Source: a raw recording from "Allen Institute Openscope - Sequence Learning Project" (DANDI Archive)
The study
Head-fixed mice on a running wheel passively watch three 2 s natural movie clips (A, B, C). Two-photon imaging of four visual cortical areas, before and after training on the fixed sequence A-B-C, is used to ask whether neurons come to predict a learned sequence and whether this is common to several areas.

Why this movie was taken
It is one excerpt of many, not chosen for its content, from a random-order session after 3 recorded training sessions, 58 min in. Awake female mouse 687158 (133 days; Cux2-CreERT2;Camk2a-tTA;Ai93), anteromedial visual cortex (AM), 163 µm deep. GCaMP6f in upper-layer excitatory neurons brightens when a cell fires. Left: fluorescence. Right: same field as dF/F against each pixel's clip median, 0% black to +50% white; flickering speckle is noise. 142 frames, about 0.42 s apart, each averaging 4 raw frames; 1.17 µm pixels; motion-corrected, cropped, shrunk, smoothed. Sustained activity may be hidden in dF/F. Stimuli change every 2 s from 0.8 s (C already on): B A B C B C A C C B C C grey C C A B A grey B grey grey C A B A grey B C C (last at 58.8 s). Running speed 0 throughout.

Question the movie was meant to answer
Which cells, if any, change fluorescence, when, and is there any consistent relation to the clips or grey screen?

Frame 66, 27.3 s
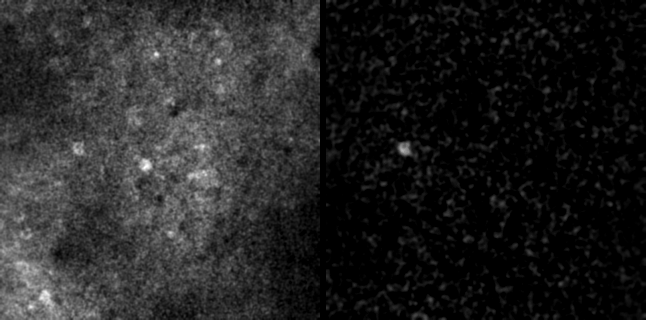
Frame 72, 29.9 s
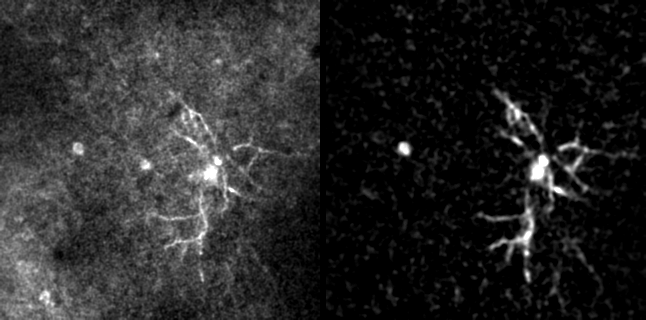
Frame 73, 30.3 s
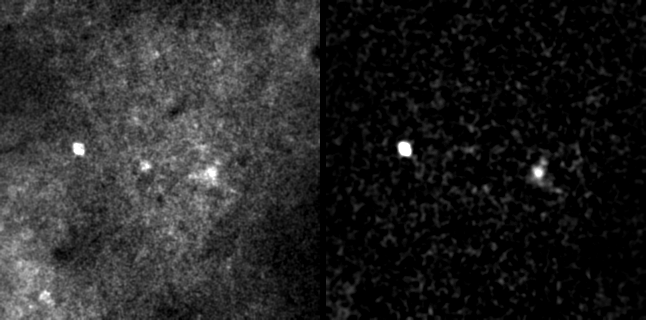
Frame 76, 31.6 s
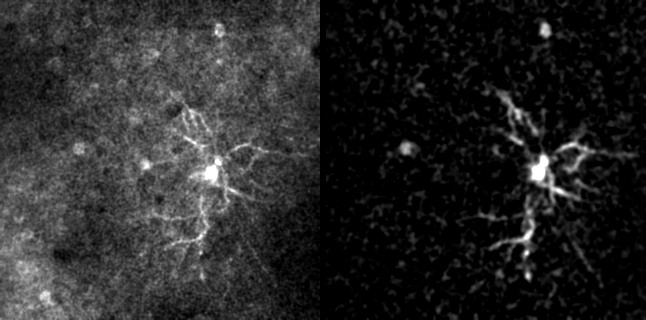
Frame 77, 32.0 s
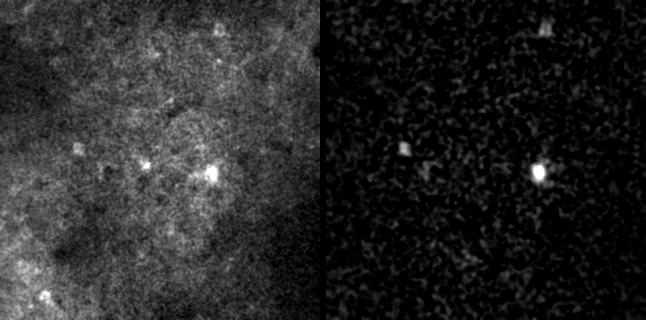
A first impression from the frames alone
Bouts follow clip changes in six successive 2 s slots, whichever stimulus came on. Frames and notes show activity at about 21.0, 23.1, 25.2, 27.3, 29.0 and 31.1 s. These times are 0.2 to 0.5 s after the switches to C, C, grey, C, C and A. The notes read this as a loose C preference, but the grey and A slots fit a response to the change itself. The response would be gated by a state lasting about 10 s, because the cell ignored most other changes. Against this, the 23.1 s bout had begun just before the switch, the 30.3 s bout was mid-clip, and the bouts at 16.4, 18.5 and 19.8 s fell at other phases. An internal rhythm near 2 s that happened to align with the clips is a strong alternative.

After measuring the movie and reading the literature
Cell favours clip C, not every change
A mouse visual-cortex cell that fired after six scene changes in a row more likely prefers one movie clip: over two days it fired in 14 of 17 showings of clip C but in only 7 of 41 other two-second slots, although inside the six-slot run itself the two readings cannot be separated.

What could not be tested comes first. The first reader's decisive check, onsets around every transition type over the whole session, needs raw data that are not available; nor are pupil or gaze. Inside the active stretch itself (14.8-32.8 s) the cell fired in 6 of 6 C slots and 3 of 3 other slots, so that stretch alone cannot separate clip preference from a gated response to change. The case rests on the rest of the minute and on the day before.

What is seen: one neuron in area AM brightened in six of six successive slots, 0.2-0.6 s after switches to C, C, grey, C, C and A, at 6 to 20 times the noise. Motion, field brightness and neighbours do not follow it, and simulated random events through the same averaging show no phase bias. One of 210 cells in six movies has such a run. It was noticed after the fact: p=0.023 with its phase taken as given, 0.22 with any phase, and outside the run onsets have no fixed phase.

The same soma was recorded the day before. Across both minutes the cell fired in 14 of 17 C slots, 7 of 41 others, and 4 of 27 slots that neither were nor followed C. Shifting the stimulus order gives a joint p=0.0012, or 0.0071 with a stricter threshold; the day before alone gives 0.034 or 0.069; this movie outside the stretch alone gives 0.10. Switches not involving C left the cell flat, and the day before 0 of 11 non-C slots beside an active slot responded. This favours C preference at about 80% and leaves gated change or C-offset firing at about 10%.

C onsets fall at 0.03-0.43 s (9 of 17), 1.26-1.41 s (5) and 1.77-2.0 s (3), with none from 0.43 to 1.26 s; a null that keeps spacing gives p=0.003, but the pattern was found post hoc. It accounts for the bouts at 16.4, 18.5 and 30.3 s, which the first reader counted as off-phase. Against it, C at 6.8 and 10.8 s evoked nothing, four events here lie outside C and its aftermath, and the cause of the slow gain is unknown: neighbours did not change.

A 2 s rhythm is not supported over the stretch or the minute. The nearest papers opened, PMC8397750 and PMC10619982, describe timed movie episodes with changing gain and near-universal movie tuning in AM-PM; only a single-cell example is left as new. No paper on this dataset was found. Verdict: true observation, reading not supported, probably ordinary clip preference in this one cell.

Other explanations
R1. Response to any change, gated by a state lasting about 10-20 s (first reader), or C plus C-offset response. For: fresh rises in grey (25.2 s) and A (31.1 s); 3/3 non-C slots active in the stretch; not excluded inside it. Against: both follow C; switch steps not involving C 0.02 (n=11) and 0.01 (n=10) against 0.18 and 0.31 to C; onsets within -0.2 to 0.6 s of a switch C 10/17, after C 4/14, neither 4/27; next to active slots the day before 0/11 non-C. About 10%.

R2. Internal rhythm near 2 s. For: several 2.1 s gaps; in frames 51-75 alone a deconvolution period scan peaks at 1.98 s, though over few events. Against: autocorrelation at 5 frames -0.01 (frames 38-81) and 0.04 (51-81); whole-clip scans prefer 1.00 s or 3.13 s; sparse events the day before. About 5%.

R3. Chance burst in a C-rich stretch. For: this movie alone outside the stretch p=0.10; any-phase run p=0.125-0.216; cell picked for activity and C one of four stimuli. Against: next-day match, joint p=0.0012-0.0071; second of 320 cell-by-stimulus tests in both movies. About 10%.

R4. Motion, light, duplicated frames, averaging: no support.

R5. Training created the C response: cannot be tested; cell not in plane in the pre-training movie, mouse running 29-71 cm/s there.

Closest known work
Nearest: PMC8397750 (opened, passages). Same: mouse L2/3 neurons answer natural movies in sparse, well-timed episodes whose timing is stable across sessions while gain varies. Differs: V1, GCaMP6s, repeated identical clips, gain changes over weeks.

PMC10619982 (opened, passages). Same: 97% of LGN, V1 and AM-PM neurons movie-selective; AM-PM average 6.3 movie-fields; tuning persists in immobile mice. Differs: electrophysiological firing rates, a longer movie, not 2 s clips in random order.

PMC10849505 (abstract only): V1 sequence learning and omission. PMC9481246 (abstract only): behavioural state modulates repeated responses.

Left as new: only one AM cell's example, in short random-order clips, on two days with gain changing over tens of seconds.

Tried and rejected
NNLS deconvolution with run merging: missed several of the six visible peaks because neighbouring events fused, so it failed its positive control; its nulls are not used. Replaced by prominence peaks with half-rise times.

Whole-clip change-locking: half-rise Rayleigh p 0.09-0.43, ISI shuffle p 0.14-0.49: not established.

Population change-locking in this movie: R=0.10, p=0.098, mean phase 0.93 s, unlike this cell. Two other movies do show population phase-locking to the 2 s slots (rec_16015088 p<0.002, rec_16015190 p=0.010), so slot-locked activity exists in the dataset, though at later mean phases (0.68 and 1.21 s).

Population gate: active fraction of other cells 0.023 in the stretch, 0.025 outside; no field-wide state seen.

rec_16015190 as pre-training control: cell absent from mean image (patch correlation 0.76, max dF/F 0.12).

Not possible: whole-session traces and transition histograms, changed clip duration, pupil and gaze.

